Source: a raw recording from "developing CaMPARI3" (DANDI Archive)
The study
CaMPARI is a fluorescent calcium sensor that violet light converts permanently from green to red while calcium is high. Its fluorescence also dims reversibly on binding calcium, opposite in sign to GCaMP. The authors expressed CaMPARI1 and candidate variants in mice with viral vectors and compared them by two-photon imaging of living visual cortex.

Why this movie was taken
It is one of many recordings made to compare variants. Variant 8 was delivered by retro-orbital PHP.N virus to mouse phpV8-4; imaging was at 950 nm, 60 µm deep by the recording's name, during visual stimulation (type and timing not stored). Left: fluorescence; active neurons should darken. Right: same area, fall below each pixel's 85th percentile in this clip, in noise units (1 black, 13 white). 150 frames, 0 to 59.6 s, about 0.4 s apart, 12 raw frames averaged each, smoothed in time and space; the first 1800 of 9640 raw frames. Crop of 172x172 px from 512x512, placed with the excerpt to include the clearest local dip in the authors' traces, so not a random sample. Scale not recorded. Motion and bleaching uncorrected; flickering mottle is noise, and tissue movement, bleaching, stray light or vessel shadows can also show.

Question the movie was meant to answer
Does this variant's fluorescence change during visual stimulation, and if so where, when and for how long?

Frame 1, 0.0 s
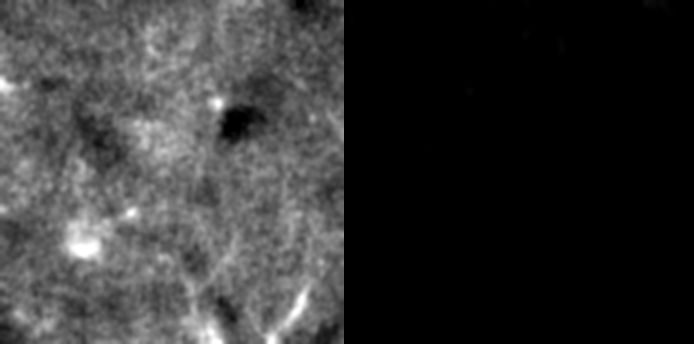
This is upper visual cortex in a living mouse, where virus-delivered CaMPARI variant 8 reports calcium in neurons. At about 60 µm the plane probably lies in layer 1, a felt of apical dendrite tufts and incoming axons with few cell bodies. The fine, even fluorescence fits such neuropil. Brighter branching processes look like dendrites, and one bright, compact body could be a labelled soma or a thick dendrite. The sharply dark patches exclude the sensor and are probably blood vessels or unlabelled cells.

When neurons fire or receive strong synaptic drive, calcium enters through voltage-gated channels and NMDA receptors, then is pumped out or buffered. Calcium binding dims CaMPARI, so activity should appear as a local darkening that recovers as calcium is cleared. Permanent conversion also needs violet light, so this reversible dimming is what the recording tests during visual stimulation.

At the start, almost no structure has dipped: the dip map is nearly black, so the sensor sits near its upper brightness, as expected if calcium is low. That is only suggestive, because uncorrected bleaching would also make the earliest frames brightest, and brightness differences between structures reflect sensor amount as well as calcium.

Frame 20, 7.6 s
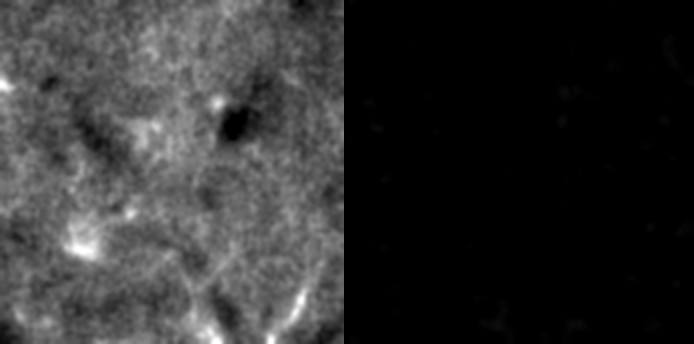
The neurons and neuropil show no calcium response that stands out from noise during these first 7.6 s. The bright soma-like body, its neighbouring bright spot, the branched dendrites and the neuropil all fade together, the whole field by about 3%. Once that shared fade is allowed for, the body keeps its share of the signal to within a few percent. A calcium rise in one cell would dim that cell more than its surroundings, so bleaching, or another slow loss of sensor brightness, explains the fade better. The dip map stays almost black partly because the sensor is still bright. Its faint flecks become slightly more numerous from about 5 s, but they change place from frame to frame and outline no cell or dendrite.

This quiet does not prove the circuit is silent. Stimulus timing is unknown, so the mouse may not yet have seen an effective stimulus. Sparse spikes or inputs confined to single spines could also raise calcium too briefly or locally to dim CaMPARI measurably after this averaging.

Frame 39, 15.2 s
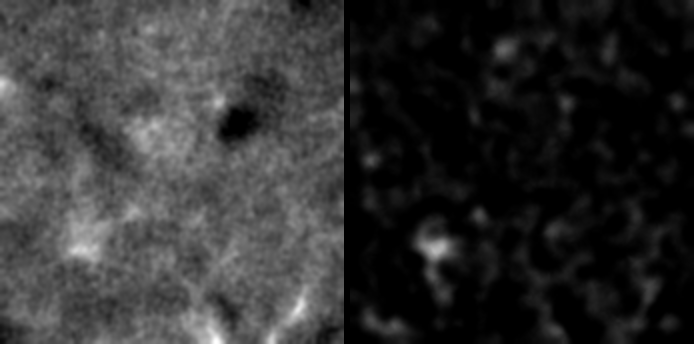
The tissue moves, and this dominates the clip's first large dip. From about 13.2 s fine dendrites blur, and at 14.4–14.8 s the bright soma-like body, its neighbouring spot, the spot beside the dark patch and the spot at the field's edge all lose contrast together. By 15.2 s they are sharpening again. Once shared fading is allowed for, the body's lower part loses about 30% of its signal and the edge spot nearly as much, so the body is not special. Bright, compact structures leaving the focal plane would dim in this way, whether or not calcium entered them.

A smaller change comes first. The body's lower side starts to dim from about 11.6 s and has lost roughly a tenth by 12.4–12.8 s, while fine processes elsewhere are still sharp. If this is one neuron, spikes or strong synaptic drive could have let calcium in through voltage-gated channels and NMDA receptors, dimming its CaMPARI. The drop is modest and runs straight into the movement, so calcium is only a possibility here, and a sensory response is unproven without stimulus timing.

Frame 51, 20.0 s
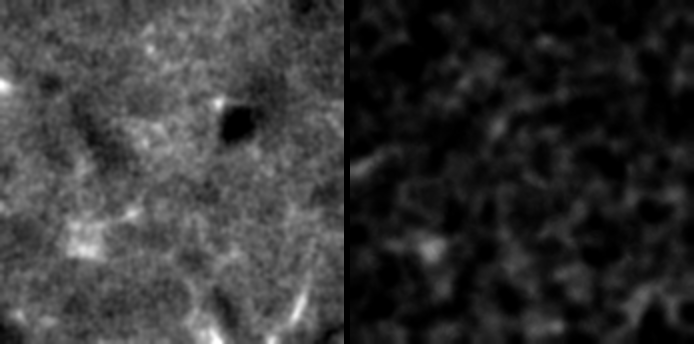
The bright soma-like body regains its brightness as the tissue settles back. Fine dendrites are nearly as sharp as before by 16.0 s, the branched dendrites and the spot beside the dark patch return with them, and most of the body's dip is gone. Such a fast, shared recovery fits tissue returning to the focal plane better than calcium being pumped out of one cell.

A weak remainder in the body then wavers, nearly disappearing at 18.4 s and returning slightly by 20.0 s. Once the fading shared by the whole field is allowed for, the body is back at its earlier level by 18.4 s, so no calcium load need persist. The small changes on either side could be weak firing, but they barely exceed noise. The neighbouring spot brightens again, then dims weakly near 18 s, just when the body is brightest, so the two do not change as one.

Elsewhere, faint dips are now more widespread but follow no particular cell or dendrite. A baseline that has kept falling since the start, probably through bleaching, explains them better than a neuropil-wide visual response.

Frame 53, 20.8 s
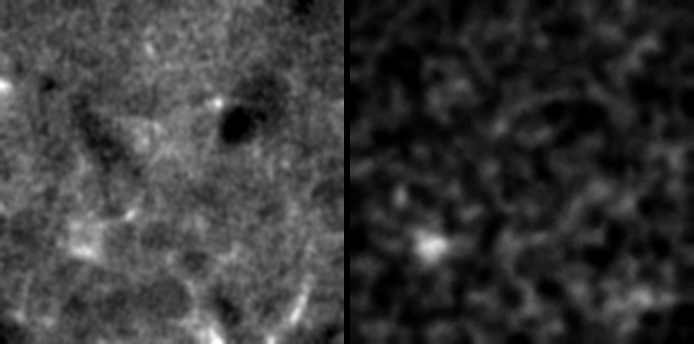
The bright soma-like body begins a second candidate calcium response: its dip strengthens steadily from 20.0 to 20.8 s. Renewed spiking or strong synaptic drive could open calcium channels faster than pumps clear the calcium, so more CaMPARI binds it and dims. Smoothing in time prevents a precise reading of the onset.

This dip differs from the one at 14.4 s. The body's interior darkens while its lower edge stays bright, the neighbouring spot and linking process change much less, and fine dendrites across the field stay as sharp as they were a second earlier. Movement large enough to blur the tissue is therefore not the cause, although a very small shift of plane through this one body could escape notice. Calcium in this cell is the simpler reading.

The whole field also fades by about 1% over the same second. That is far too little to explain the body's dip. It could be weak, spread-out activity in the neuropil or a change in light, and nothing here separates them. Local neuropil dips, including a faint arc near the dark patch, are no stronger than the flicker.

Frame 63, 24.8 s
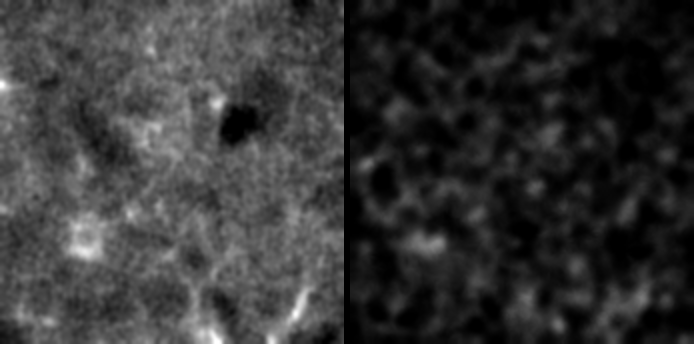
The bright body completes its second candidate calcium response. Its dip peaks at 21.6–22.0 s, when the lower edge, still bright at 20.8 s, also dims and the lower part of the body has lost about a fifth of its signal. Roughly half of that is regained by 22.8 s, and a weaker remainder fades through 24.8 s. This fits calcium entering the cell during a burst of spikes, then being pumped out and released by CaMPARI. Layer 2/3 neurons in visual cortex shown moving gratings dimmed by a median of about 10% with CaMPARI1 [PMC9871923], so the size is plausible.

As it recovers, the body looks like a bright ring around a dimmer centre. That would suit a soma with sensor in its cytoplasm and little in its nucleus, perhaps a layer 1 interneuron or a very superficial pyramidal cell, though the dim centre is faint.

Calcium is much better supported here than at 14.4 s. Fine dendrites stay sharp through the peak, and the curved dendrite and surrounding neuropil show no comparable dip. The spot beside the dark patch dims briefly, but within the usual variation of so small a structure. A link to the visual stimulus remains untested.

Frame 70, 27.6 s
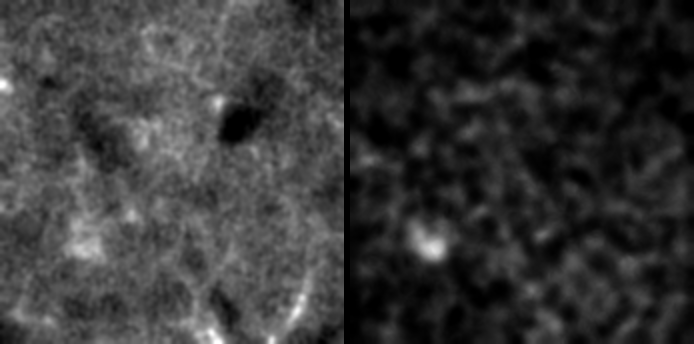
The bright soma-like body begins a third candidate calcium response. The dip left from the second fades almost into the background by 25.6–26.4 s, and the body is back at its resting share of the signal, as expected if pumps have restored resting calcium and CaMPARI has released it. The body then dims progressively from 26.8 to 27.6 s, most strongly along its lower side, with no sign yet of recovery. A fresh burst of spikes could produce this rise in calcium, since lingering calcium should only have continued to fall.

The dip stays largely confined to the body; the neighbouring spot, the spot beside the dark patch and the curved dendrite show no comparable change. That favours calcium in this one cell over bleaching or a shared loss of light. Movement is also unlikely, because the dendrites and fine outlines across the field keep their sharpness while the body dims.

Repeated events could reflect repeated stimuli or spontaneous firing; without stimulus times, their spacing cannot decide.

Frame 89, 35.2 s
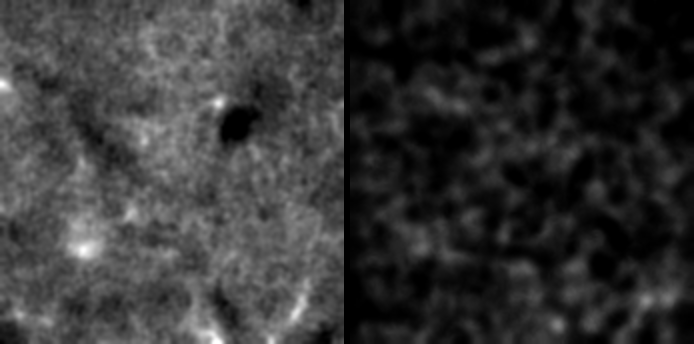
The bright soma-like body's third candidate calcium response peaks at about 28.0–28.8 s, when its lower side has lost roughly a sixth of its signal, then recovers in two steps. Most of the dip is gone by 30.0 s, a weaker one returns near 30.8 s, and the body is back to its resting share of the signal by about 32.0 s. Pumps clearing a burst's calcium load would explain the fall, and the brief return could be a little more firing. Recovery takes about three seconds from the peak, no longer than after the second event. The weak lower-side dip still seen near 33 s is close to noise.

Calcium gains support over focus here: the branched dendrite and fine outlines are similarly sharp at 28.8 and 34.0 s, yet the body is strongly dimmed only at 28.8 s. A faint dip recurs at the neighbouring spot from 27.6 to 30.0 s, perhaps calcium in a connected process, but it barely exceeds noise.

The body ends as a compact bright patch, not a ring, so the ring at 24.8 s is weaker evidence for a nucleus than I suggested. The neuropil shows no sustained matching response.

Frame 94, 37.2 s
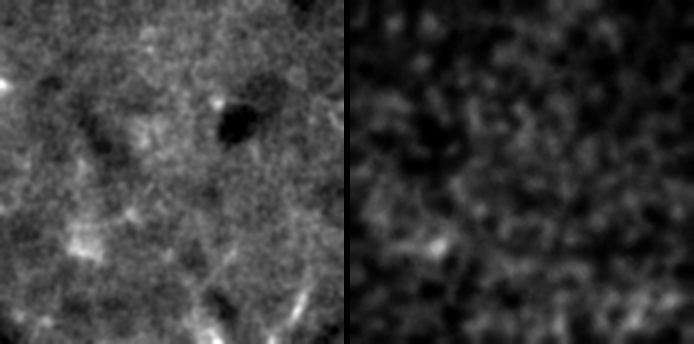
The bright soma-like body dims again, but only weakly. A dip confined to its core emerges at 36.0 s, is deepest near 36.4–36.8 s at about 7% of the core's signal, and is easing by 37.2 s, when a faint extension appears on the side away from the neighbouring spot. If the cell is firing again, calcium entering through voltage-gated channels would be binding CaMPARI faster than pumps remove it, and a smaller dip would mean fewer spikes than in the second or third event.

That reading is much less secure than at 28.8 s. Similarly bright structures elsewhere vary by as much without any sign of activity, and the rest of the body hardly changes, so this may be noise. The extension is no stronger than the surrounding flicker and is poor evidence for a dendrite sharing a calcium load. Movement is not needed to explain the change, because the dendrites across the field stay equally sharp. The neighbouring spot shows no clear early dip, and the wider neuropil still shows no coherent response.

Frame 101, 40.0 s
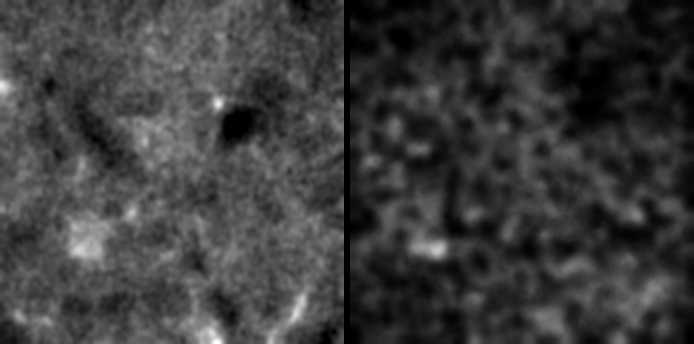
The bright soma-like body recovers, then begins to dim once more. Its weak dip fades between 37.6 and 38.8 s, and by 38.8–39.2 s the body is back at its resting share of the signal. Some dip seems to persist only because the whole field has faded since the start. From 39.6 s the lower side dims again and is still dimming at 40.0 s. If both changes are calcium, pumps cleared the first small load before renewed spiking brought in more, making these two short events and not one prolonged one.

The evidence for calcium is modest, because the new dip is still shallow. The field as a whole also fades by a little under 1% from 39.2 to 40.0 s, which adds slightly to it. Fine processes keep nearly the same sharpness, so a real shift of the focal plane is not apparent. The neighbouring spot dims faintly around 37.6–38.4 s, as the body recovers, within the usual variation of so small a structure. The neuropil still shows no local response that follows a cell or dendrite.

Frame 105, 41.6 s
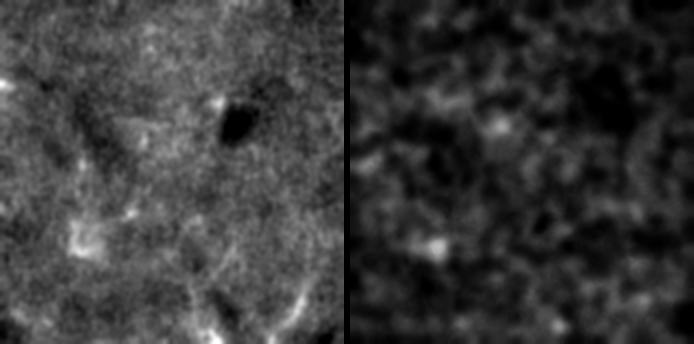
The bright soma-like body stays dimmed, so if this is calcium, renewed entry is still roughly keeping pace with the pumps. Its dip is deepest at 40.8–41.2 s, when the lower side has lost about 9% of its signal, and begins to ease by 41.6 s. Meanwhile the dip contracts toward the side facing the neighbouring spot. Calcium should spread quickly through so small a cell body, so the uneven shape is more likely noise on a weak dip than a real calcium gradient.

The event is about half as deep as those at 21.6 and 28.8 s. Bright structures elsewhere sometimes vary nearly as much, so calcium is plausible but not secure. The body shows a bright rim on two sides around a dimmer interior at 41.6 s, but a rim on only two sides does not establish a nucleus. The dendrites across the field show no clear change of plane.

A small new dip in the neuropil between the oblique shadow and the dark patch strengthens by 41.6 s. It could be a dendrite taking up calcium, but no labelled process lies there and flicker of this size occurs elsewhere. The curved dendrite dims weakly near 40.4–40.8 s, then recovers.

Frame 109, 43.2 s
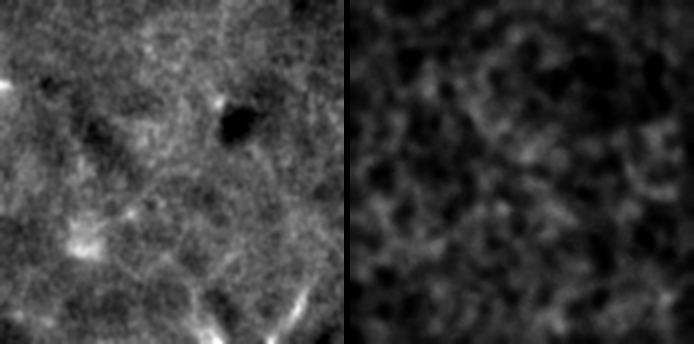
The bright soma-like body recovers from this candidate calcium response, as expected once calcium entry slows and pumps outpace it, letting CaMPARI release calcium and brighten. The dip weakens by 42.0 s, and from 42.4 s the body is back at its resting share of the signal and stays there through 43.2 s. The interior refills with signal as the dip fades, so the dim centre at 41.6 s was at least partly transient and is weak evidence for a nucleus.

A fine process running from the body past the neighbouring spot stands out at 43.2 s. It is probably a neurite of this cell, continuing beyond the spot. It is present at other times too, though less distinctly, and the rest of the field does not sharpen clearly with it, so its prominence does not show that the plane moved. Recovery came first in any case, which modestly favours calcium.

The small neuropil dip persists through 42.4 s and then fades, while another appears beside it and peaks near 42.8 s. The branched dendrite's base also dims weakly around 42.0–42.4 s. These could be local dendritic calcium, but they are faint and brief enough for noise. No coherent neuropil response follows.

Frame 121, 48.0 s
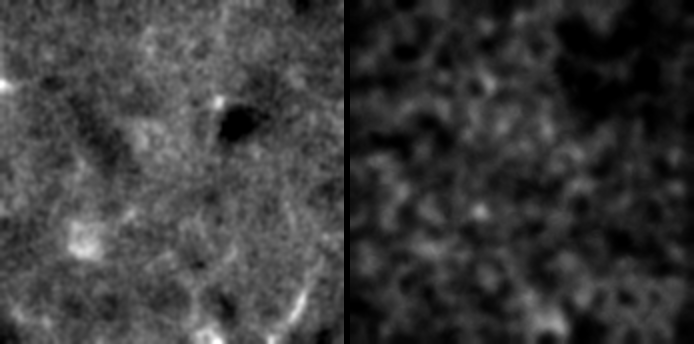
The bright soma-like body dims in another weak candidate calcium response. Its dip emerges at 44.0 s, is deepest near 44.8 s at about 7% of the lower side's signal, eases by 45.6 s and is gone by about 46.4 s. A short burst of spikes, with calcium then pumped out, would fit. The dip is only a third as deep as at 21.6 s, and other bright structures vary as much, so this event cannot be told from noise by itself. Fine processes stay sharp across it, so movement is not indicated.

As the body recovers, a weak dip follows its lower edge at 46.4 s, then the neighbouring spot dims at 47.2–47.6 s and partly recovers by 48.0 s. A thin process joins the two, so they may belong to one neuron. However, back-propagating spikes would reach a nearby dendrite within milliseconds, so a lag of over 2 s would need separate local input. The spot is small and its signal noisy, and this dip is close to its usual variation, so it is weak evidence for either. The branched dendrite's base also dims from 46.4 s. No coherent neuropil response appears.

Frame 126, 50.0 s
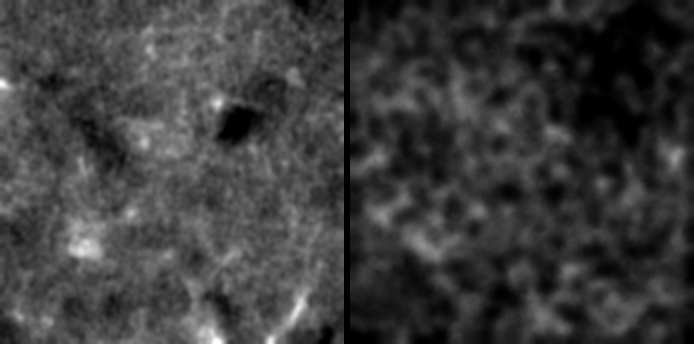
The bright soma-like body stays at rest. A weak dip on its lower side appears slightly stronger at 48.8–49.2 s, then spreads by 49.6–50.0 s into a faint band reaching past the body's edge. Once the field's slow fading is allowed for, the body's lower part changes by only a few percent and is near its brightest at 50.0 s, so its calcium is probably at resting level. The band does not keep to the body's outline and is no response of this cell. The neighbouring spot's dip fades into the background and the branched dendrite's base mostly brightens again, leaving no sign of calcium sustained in either.

A small dip appears near the field's edge, beyond the dark patch, at 49.2 s and persists through 50.0 s. It could be calcium in a dendrite, but no distinct labelled process lies there and it is as faint as the flicker elsewhere. The dendrites keep the same sharpness throughout, with no sign that the plane has shifted. The neuropil still shows no coherent response.

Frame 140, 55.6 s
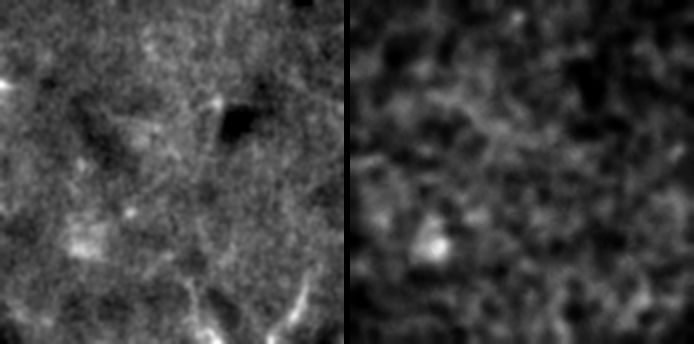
The bright soma-like body dims in a further candidate calcium response, with two phases. A small dip on its lower side appears from about 52.0 s, reaches about 6% of the signal there at 52.4–52.8 s and weakens by 53.6 s. A broader dip then covers much of the body at 54.8–55.2 s and persists, slightly weaker, at 55.6 s. If this is calcium, renewed spiking brought in more just as pumps had nearly cleared the first load.

The second phase is the more convincing. The body as a whole loses about 8% of its signal, more than almost any patch of neuropil of the same size at any time after the tissue settled, though less than at 21.6 or 28.8 s. The first phase alone is within noise. A fine fork above the branched dendrite is easier to see at 53.6 s and thin processes show beside the dark patch at 55.6 s, but the field's overall sharpness does not change, so these are weak evidence of movement.

A diffuse neuropil dip between that patch and the oblique shadow is no stronger than the flicker. The neighbouring spot stays distinct, with no clear dip. The edge dip seen at 50.0 s does not last.

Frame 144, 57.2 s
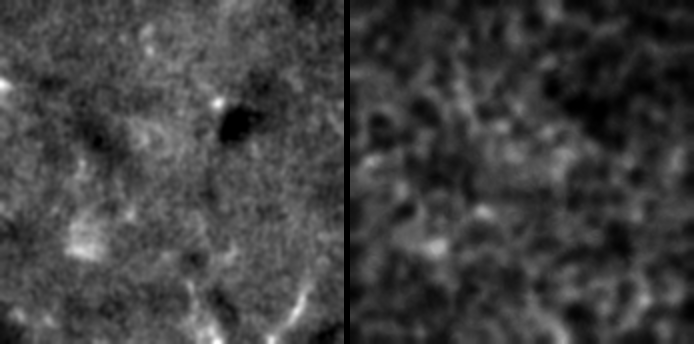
The bright soma-like body recovers from the second phase of its latest candidate response, as expected if calcium entry has slowed and pumps are clearing the load. Its dip holds through 56.0 s, then weakens and shrinks to the lower side. By 57.2 s the body is back at its resting share of the signal; the trace of dip still seen there reflects the whole field's slow fading since the start.

The neighbouring spot dims as the body recovers, fading into the neuropil by 56.8–57.2 s. A similar order was seen at 44.8–47.6 s, but a connected dendrite should not lag its soma's spikes this long. Separate local input is possible. The spot's change is small enough for noise, and the field as a whole shows no refocusing that would link the two.

A faint branching dip between the oblique shadow and the dark patch appears at 56.4–56.8 s and breaks up by 57.2 s. It could be dendritic calcium, but it traces no labelled process and is no stronger than the flicker. The base of the branched dendrite also dims weakly, again with no coherent neuropil response.

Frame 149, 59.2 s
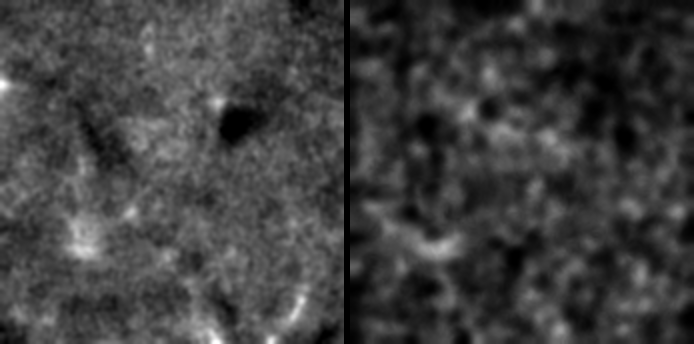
The bright soma-like body stays close to rest. Its lower side dims slightly at 58.0–58.4 s, by about 5%, while the rest of the body hardly changes, and by 59.2 s the lower side is at or above its resting share of the signal. Slight renewed spiking could do this, but the change is no larger than the usual variation of bright structures here, so I would not count it as a further calcium response. The weak band along the lower edge at 59.2 s, which reaches past the body on the side away from the neighbouring spot, resembles the one at 50.0 s and again does not follow the cell's outline.

The neighbouring spot brightens over the same interval, losing its dip by 58.8–59.2 s, while their link becomes visible. That argues against a shared loss of light or one calcium load filling both, although both changes are near noise.

The oblique shadow looks longer and crisper by 59.2 s, but frames at the very end are averaged with fewer neighbours and look grainier, so this need not be tissue movement. The neuropil shows no coherent response, and a link to the visual stimulus remains untested.

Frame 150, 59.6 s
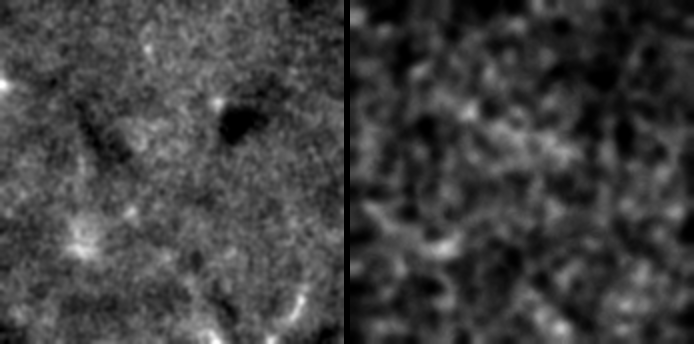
The bright soma-like body is at rest as the clip ends. A weak dip still shows on the side facing the neighbouring spot, but the whole field has faded since the start. Against that fading the body is as bright as in the quiet first seconds, so no calcium load need remain. Weak dips beside the dark patch and at the base of the branched dendrite are no larger than the flicker.

Over the minute, this one body dimmed repeatedly for seconds at a time and brightened fully again. That is how reversible CaMPARI dimming should look if bursts of spikes load a neuron with calcium. The events at 21.6–22.0 and 28.8 s are the most convincing, because they were deepest and nearby structures stayed steady and sharp. The broad dip at 54.8–55.2 s comes next; those near 36.6, 41 and 45 s are weak enough to be noise singly. Only the dip at 14.4 s came with clear tissue movement. The neuropil showed no response confined to a cell or dendrite, and without stimulus times no single dip can be assigned to a visual stimulus.

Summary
CaMPARI variant 8 reports calcium in superficial cortical neurons and their neuropil. Firing or synaptic drive lets calcium in, bound sensor dims, and fluorescence returns as pumps and buffers lower calcium. This movie shows the dimming, while the calcium cause is inferred.

All labelled structures faded together, the field by about 9% in the first 24 s and slowly after, probably from bleaching. On top of this, one soma-like body dimmed repeatedly and each time regained its share of the signal. Its largest dip, at 14.4 s, came with the clip's only clear tissue movement, although a small dip began near 11.6 s, before it. The dips at 21.6–22.0 s (about 20% of its lower part's signal) and 28.0–28.8 s (about 17%) exceeded anything elsewhere while fine processes stayed sharp. Later dips near 36.6, 41, 44.8 and 52.5 s were 6–9% and, singly, close to noise; a broader one at 54.8–55.2 s was firmer.

Neighbouring processes changed no more than noise. The neuropil showed no response confined to a cell or dendrite.

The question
The movie answers partly. Fluorescence in the soma-like body probably falls reversibly with calcium, for about 2–2.5 s at half depth, with tails to about 5 s. The frames at 21.6–22.0 and 28.8 s are the strongest evidence. The dip at 14.4 s is mostly movement. At 50.0 s, and at the end, the body is at rest and the weak dip shown comes from the shared fade.

Whether the dips follow the visual stimulus is not proven, because stimulus times are missing, but there is a hint. After the movement, the body was dimmer in the second half of every 8 s cycle counted from the recording's start, a consistency found in only 1–3% of other patches in this crop. In another recording of this dataset, from a different mouse and variant but of the same length, the whole neuropil dims every 8 s, starting about 4 s into each cycle. One cell in a crop chosen for a clear dip cannot show how often this variant responds.

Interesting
1. The body's main dips came 7–8 s apart: about 14.4, 21.6, 28.8, 36.6, 44.8 and 52.5 s. A closely related study showed gratings for 4 s with 4 or 8 s of grey, 8 directions five times [PMC9871923]; forty 8 s trials would fill this 9640-frame recording of about 321 s almost exactly. A stimulus-driven response is therefore a good candidate. Confidence is low to moderate: the 28.8 s dip began about a second before the inferred stimulus onset, and weaker dips near 41 and 58 s fall outside the pattern. Stimulus logs and the remaining frames would test it.

2. The dips became shallower, from about 20% to 5–9%, while the body kept recovering fully. This could mean tuning to some stimulus directions, adaptation to repeated stimuli, or chance in a few events. Confidence is low. Averaging the response to each direction over the whole recording would separate these.

3. A thin process joins the body to the neighbouring spot and runs on beyond it, so the spot may lie on the same neuron. Yet it showed no clear dip with the body's best events and dimmed weakly after two later ones (47.2–47.6 and 56.8–57.6 s). It may be a separate process, a stretch with its own input, or simply too small and noisy to follow. Confidence is low. A z-stack tracing the connection, plus a calcium-insensitive second label, would decide.

